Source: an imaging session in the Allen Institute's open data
# Flicker from a faint motor cortex neuron mimicked learning

A mouse can learn within minutes to fire one chosen neuron in its motor cortex, if that neuron's activity brings it water. This session shows what happens when the link between neuron and water is largely chance. The chosen cell glowed so faintly that random flicker in its measured light moved the water port. The rewards went up and down as if the mouse were learning, forgetting and relearning, yet the cell showed no sign of being trained. It does seem to have fired a few large bursts, and one brought the port in less than half the usual time. But the bursts did not become a habit.

The mouse meanwhile kept working. It reached for the approaching port with slow licks and drank with faster ones. The evidence about cortical activity is thin: a handful of probable calcium events, and a limit on how strongly the chosen cell followed the task. All measurements come from one session in one mouse.

## The circuit and the task

Layer 2/3 of motor cortex is a recurrent network that combines sensory and long-range input and passes its activity to the deeper output layers. A brain-computer interface gives one of its cells, the conditioned neuron, a direct effect on the world. The brain is never told which cell this is. It has to find out from the consequences.

Other work shows that it can. In a study of this task (Daie and colleagues, bioRxiv preprint, 2026), the conditioned neuron's response grew 2.2-fold over 40 trials while most of its neighbours changed little. Brief bursts drove the port, with most of the travel in the last second before reward. Learning came with changes in local connections. Those mice carried a transgene for a calcium indicator, a protein that brightens when a neuron fires.

The mouse here was a 90-day-old wild-type male, injected 34 days earlier, presumably with a virus carrying such an indicator. The records name neither the indicator nor the cell type, and do not say how much training came before. A two-photon microscope followed 18 hand-picked spots in primary motor cortex, about 125 µm deep, near the top of layer 2/3, and their brightness was read in about two-thirds of its frames. I call them cells, although there are no images to confirm that each was a cell body, and their light includes some from the surrounding tissue.

Each trial began with a tone. When the conditioned neuron's brightness passed a threshold, the port stepped toward the mouth. Eleven steps, about 6 mm, within ten seconds made water available. The port followed the cell with a delay of about 1.2 s for the first three minutes and 0.4 s afterwards. The mouse earned 16 rewards in 104 trials over 21 minutes.

## Large calcium events were rare and local

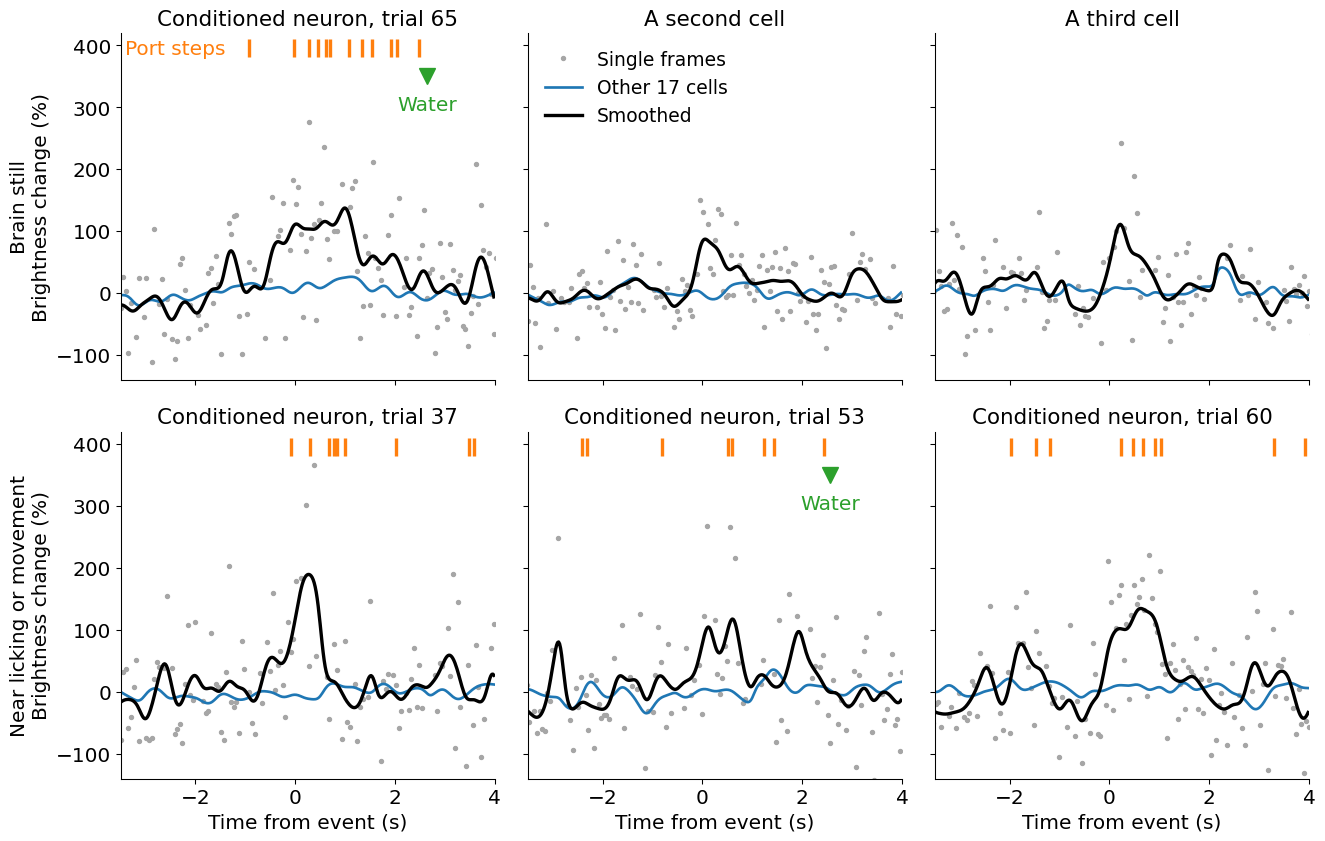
During the 12 minutes in which the brain was still and the tongue was off the port, only six events stood clearly above the noise, in four of the 18 cells. The same frames in scrambled order gave one on average (p about 0.001), so one or two of the six may be false. The top row of the figure shows three of them.

Each event roughly doubled the cell's brightness, with rises of 90 to 160% over the first 0.3 s. Five lasted 0.3 to 0.6 s at half height. The other 17 cells, taken together, changed by between −9 and +17% at those moments, so the events were not waves passing through the whole tissue. The likely cause is a burst of spikes letting calcium into a neuron. Fifteen more events occurred near licking or brain movement, when firing is hard to tell from displacement.

The sixth still-period event belonged to the conditioned neuron and lasted about 1.8 s. On that trial, the 65th, the port arrived in 3.2 s. The median for rewarded trials was 7.3 s, and the next fastest took 5.6 s. This is the clearest instance of the interface working as designed. The next 19 trials all failed, as had the 11 before it.

The conditioned neuron had four other large events in the task, on trials 37, 53, 57 and 60 (the bottom row shows three). Each roughly doubled its brightness and drove three to five steps, and the first two trials ended in water. All came near licking or brain movement. Similar shifts of the brain at other times brightened this cell by only about 5%, so these events may also have been firing, perhaps tied to movements of the body. The cell had also nearly tripled its brightness once, for about a second, before the task began.

These counts do not show that the cortex was silent. In a typical cell, an artificial event that briefly doubled the brightness was found only 4% of the time, and one that tripled it 57% of the time. Even in transgenic mice, population imaging often catches fewer than 10% of single spikes (Huang and colleagues, eLife, 2021). What can be said is that very large events were scarce. Smaller bursts could have been common and gone unseen.

## Flicker moved the port

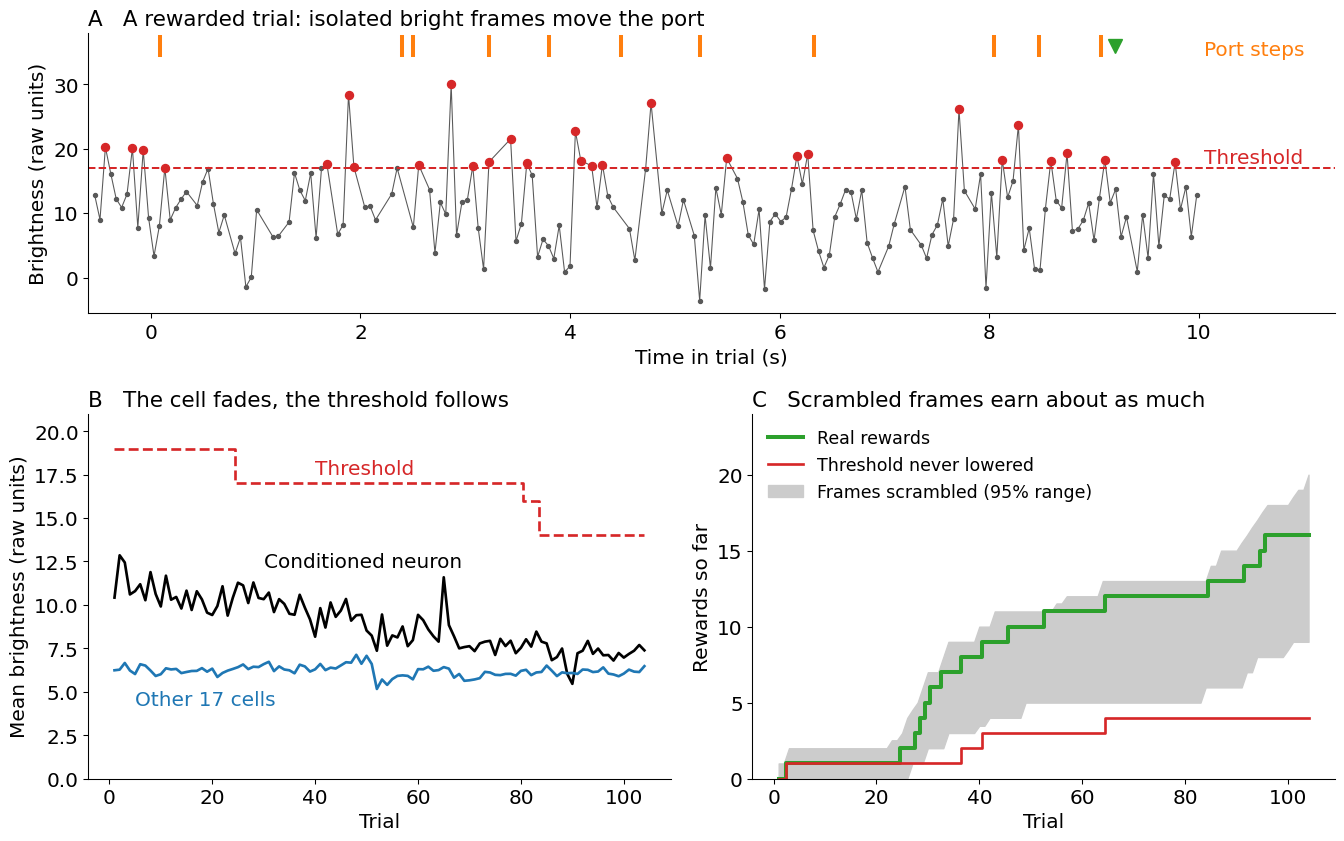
The port did obey the light from the conditioned neuron. Applying the published control rule to that light predicts 681 steps, against 682 observed. It follows the number of steps from trial to trial (correlation 0.88) and yields 17 rewards, including 14 of the real 16.

But little of that light's variation looked like calcium. A calcium signal outlasts a frame, which took a twentieth of a second. About 96% of this cell's variance, leaving slow drift aside, did not carry over to the next frames. Of 1,202 threshold crossings, 89% lasted a single reading, close to the 91% found in scrambled frames. Panel A shows a rewarded trial in which the port crept forward on scattered bright readings.

Scrambling the frames within each minute destroys both bursts and their timing in the trial. The scrambled signal still earns 14 rewards on average, with a 95% range of 9 to 20 (panel C). A small contribution from real firing fits within that range, but none is needed to explain the total.

The probable mechanism is the randomness of photon arrival, together with detector noise. The cell's brightness averaged 8.7 raw units and varied by 5.6. The threshold sat only 1.2 to 1.6 standard deviations above the mean, so chance crossed it often.

The cell still had a way to move the port. Flicker averages out over ten seconds, and slower changes, whether firing or movement, made up about half of the trial-to-trial variance in its mean brightness. Any lasting rise lifts more of the flicker over the threshold. Under the same rule, a steady 20% brightening would have earned about 38 rewards.

## The cell faded, and success followed the threshold

The conditioned neuron lost 34% of its brightness between the first and last two minutes (panel B). The other cells' average fell by only 2%, but this hides opposite changes. Two faded by 43% and 49%, while several dim ones brightened by up to 34%, as if the background had risen. As the conditioned neuron dimmed, the threshold was lowered three times.

Success followed these adjustments. The mouse won 1 of the first 24 trials. The threshold dropped at about trial 25, and it won 9 of the next 22. As the cell faded further it won only 2 of 37. Two more reductions came in quick succession, and the second also made the port 1.8 times as sensitive to light above the threshold. The mouse then won 4 of the last 21.

Scrambled frames give the same pattern, with about 1, 7, 1 and 5 rewards in the four stretches. Had the settings stayed as they began, the recorded signal would have earned only about four rewards in all. The rise from 4% to 41% success came at just the stage when mice normally learn this task, but it needs no plasticity to explain it.

The cause of the fading is unknown. The cell had already dimmed by 29% during four minutes of imaging before the task, so training is an unlikely cause. The brain drifted nearly 2 µm in depth over those minutes, and the whole field later jumped about 3 µm sideways, around trial 67. Bleaching of the indicator, displacement of the cell and a real fall in firing are all possible. Bleaching is my guess.

## The conditioned neuron did not follow the trial

A trained neuron should become active when activity pays. This one changed by −0.4% in the two seconds after the tone, with a 95% interval of −5 to +4%. It was no brighter during unrewarded trials than in the pauses after them (−0.6%, interval −4 to +3%). Neither measure grew over the session. None of the other cells had a reliable response to the tone.

There is one hint that the circuit registered the trial. Two other cells were 6% and 9% brighter during unrewarded trials than in the pause that followed. Both kept this preference in each half of the session, and after allowing for brain movement. Only one remained significant, narrowly, once changes shared by the whole field were removed. That cell might carry a weak signal of engagement or of the moving port, but the effect is small enough to be an artefact.

Nothing can be said about ensembles. Pairs of cells had correlations of up to 0.28 within a frame, which fell below 0.05 one frame later. Shared calcium activity would persist longer, so this points to electrical interference.

## The tongue licked slowly when seeking and faster when drinking

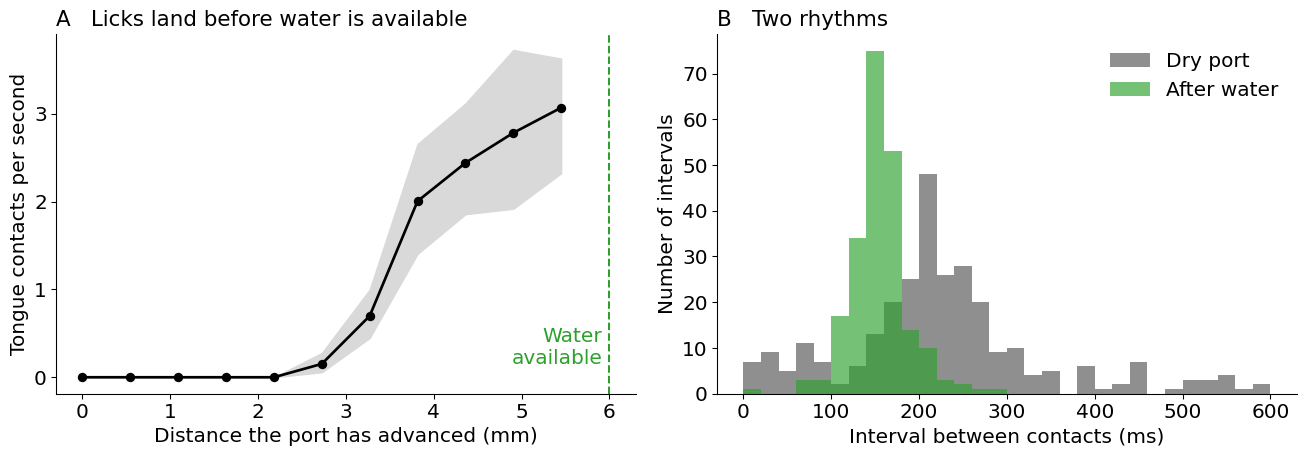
The mouse did not wait for water before licking. Its tongue never touched the port during the first 2.2 mm of travel. Contacts rose to 2.0 per second at 3.8 mm and 3.1 per second one step short of the goal (panel A). The sensor registers only contact, so this curve partly reflects the tongue's reach.

On 14 of the 16 rewarded trials the mouse had already touched the port before it arrived, and water was collected a median of 0.10 s after arrival. Licking also carried on when a near miss timed out and the port stayed in reach, at 2.1 contacts per second just before the unsignalled deadline and 2.4 just after. The mouse seems to have attended to the port more than to the clock.

Water changed the rhythm (panel B). Contacts on the dry port came about 229 ms apart, or 4.4 per second. After water they came 153 ms apart, or 6.5 per second, and more regularly. The rhythm quickened on 13 of the 14 trials that allowed the comparison. Missed contacts alone would double the interval, and it was only half as long again. Distance explains some of the difference, since dry intervals shortened from about 265 ms at the edge of reach, but they were still 210 to 220 ms at the two nearest positions. The fast rhythm then ran down on all 16 trials, from about 130 ms in the first half second to 180 ms beyond a second and a half.

From other work, the drinking rhythm is set by a pattern generator in the brainstem's reticular formation, while motor cortex and cerebellum help to start and aim licks (see Bina and colleagues, Journal of Physiology, 2025). The slow licks may have been individually aimed reaches, with water on the tongue handing control to the brainstem rhythm. The gradual slowing fits just as well with one generator that water briefly speeds up. This session did not record those circuits.

Effort may have tracked the supply of water. At matched port positions, contacts fell from 2.1 to 1.3 per second during the long lean stretch, then rose to 3.3 when rewards returned. The dip is uncertain (p = 0.07), but the vigorous late licking argues against satiety as the reason for poor performance.

## The apparent reward cell moved with the brain

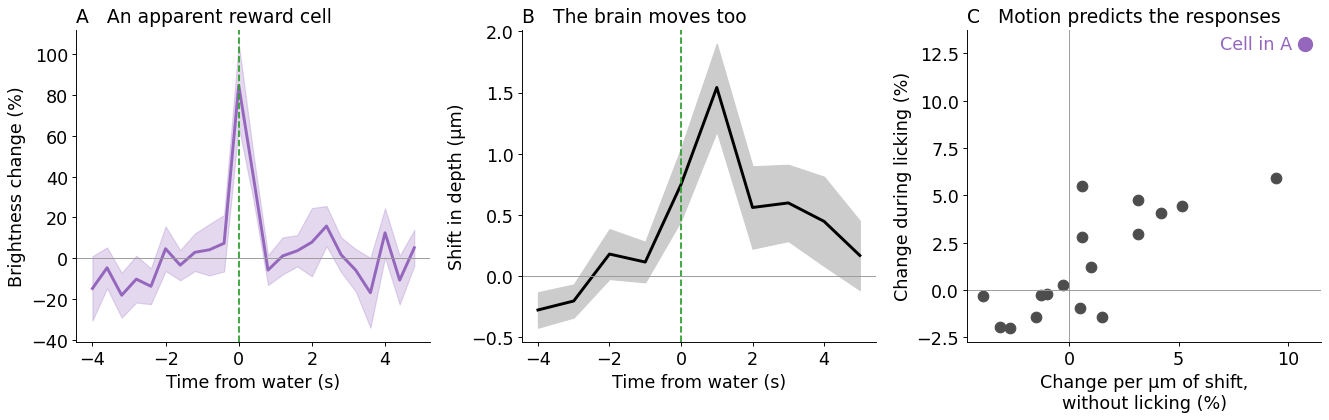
One cell brightened by 53% in the 0.8 s around water delivery, with a sharp peak (panel A). It also brightened by 13% during licking, and several other cells by 3 to 6%. Such responses would be unsurprising in motor cortex.

However, the brain moved at the same moments. It shifted about 0.8 µm in depth during licking and about 1.5 µm around reward (panel B, where the motion estimate lags by up to a second). Movement in depth carries structures into or out of focus, a known source of false signals (Ryan and colleagues, Journal of Physiology, 2020).

Each cell's sensitivity to depth, measured when the mouse was not touching the port, predicted its change during licking. The correlation across the 18 cells was 0.87, or 0.79 without the strongest cell (panel C). Motion accounted for half or more of that cell's licking response, and left no reliable response in the others. The apparent reward cell brightened by 77% on the nine rewards with a clear shift, and by a non-significant 22% on the other seven. It also brightened by 24% during jolts that came without water.

The logged shift predicts only about a quarter of its reward peak, so real firing cannot be excluded. But the motion estimate is slow and would understate a brief jolt. The simplest account is that movements of the jaw and tongue pushed a small bright structure into focus.

## What this suggests about learning

The session shows a mouse that kept pursuing the port, rewards at a level that chance could supply, and a conditioned neuron with no detectable change in its relation to the task.

My interpretation is that reward was a poor teacher here. It can strengthen a pattern of activity only if that pattern comes before reward more often than at other times. More firing would have paid, but most steps of the port followed noise, which arose in the measurement and had no counterpart in the brain. Large events in the conditioned neuron preceded only three of the 16 rewards, and none was seen after trial 65. One session cannot prove that the faint signal is why no learning appeared, and a small change in firing could have gone unseen. It does show that a rising reward rate, taken alone, is no evidence that a neuron has been trained.

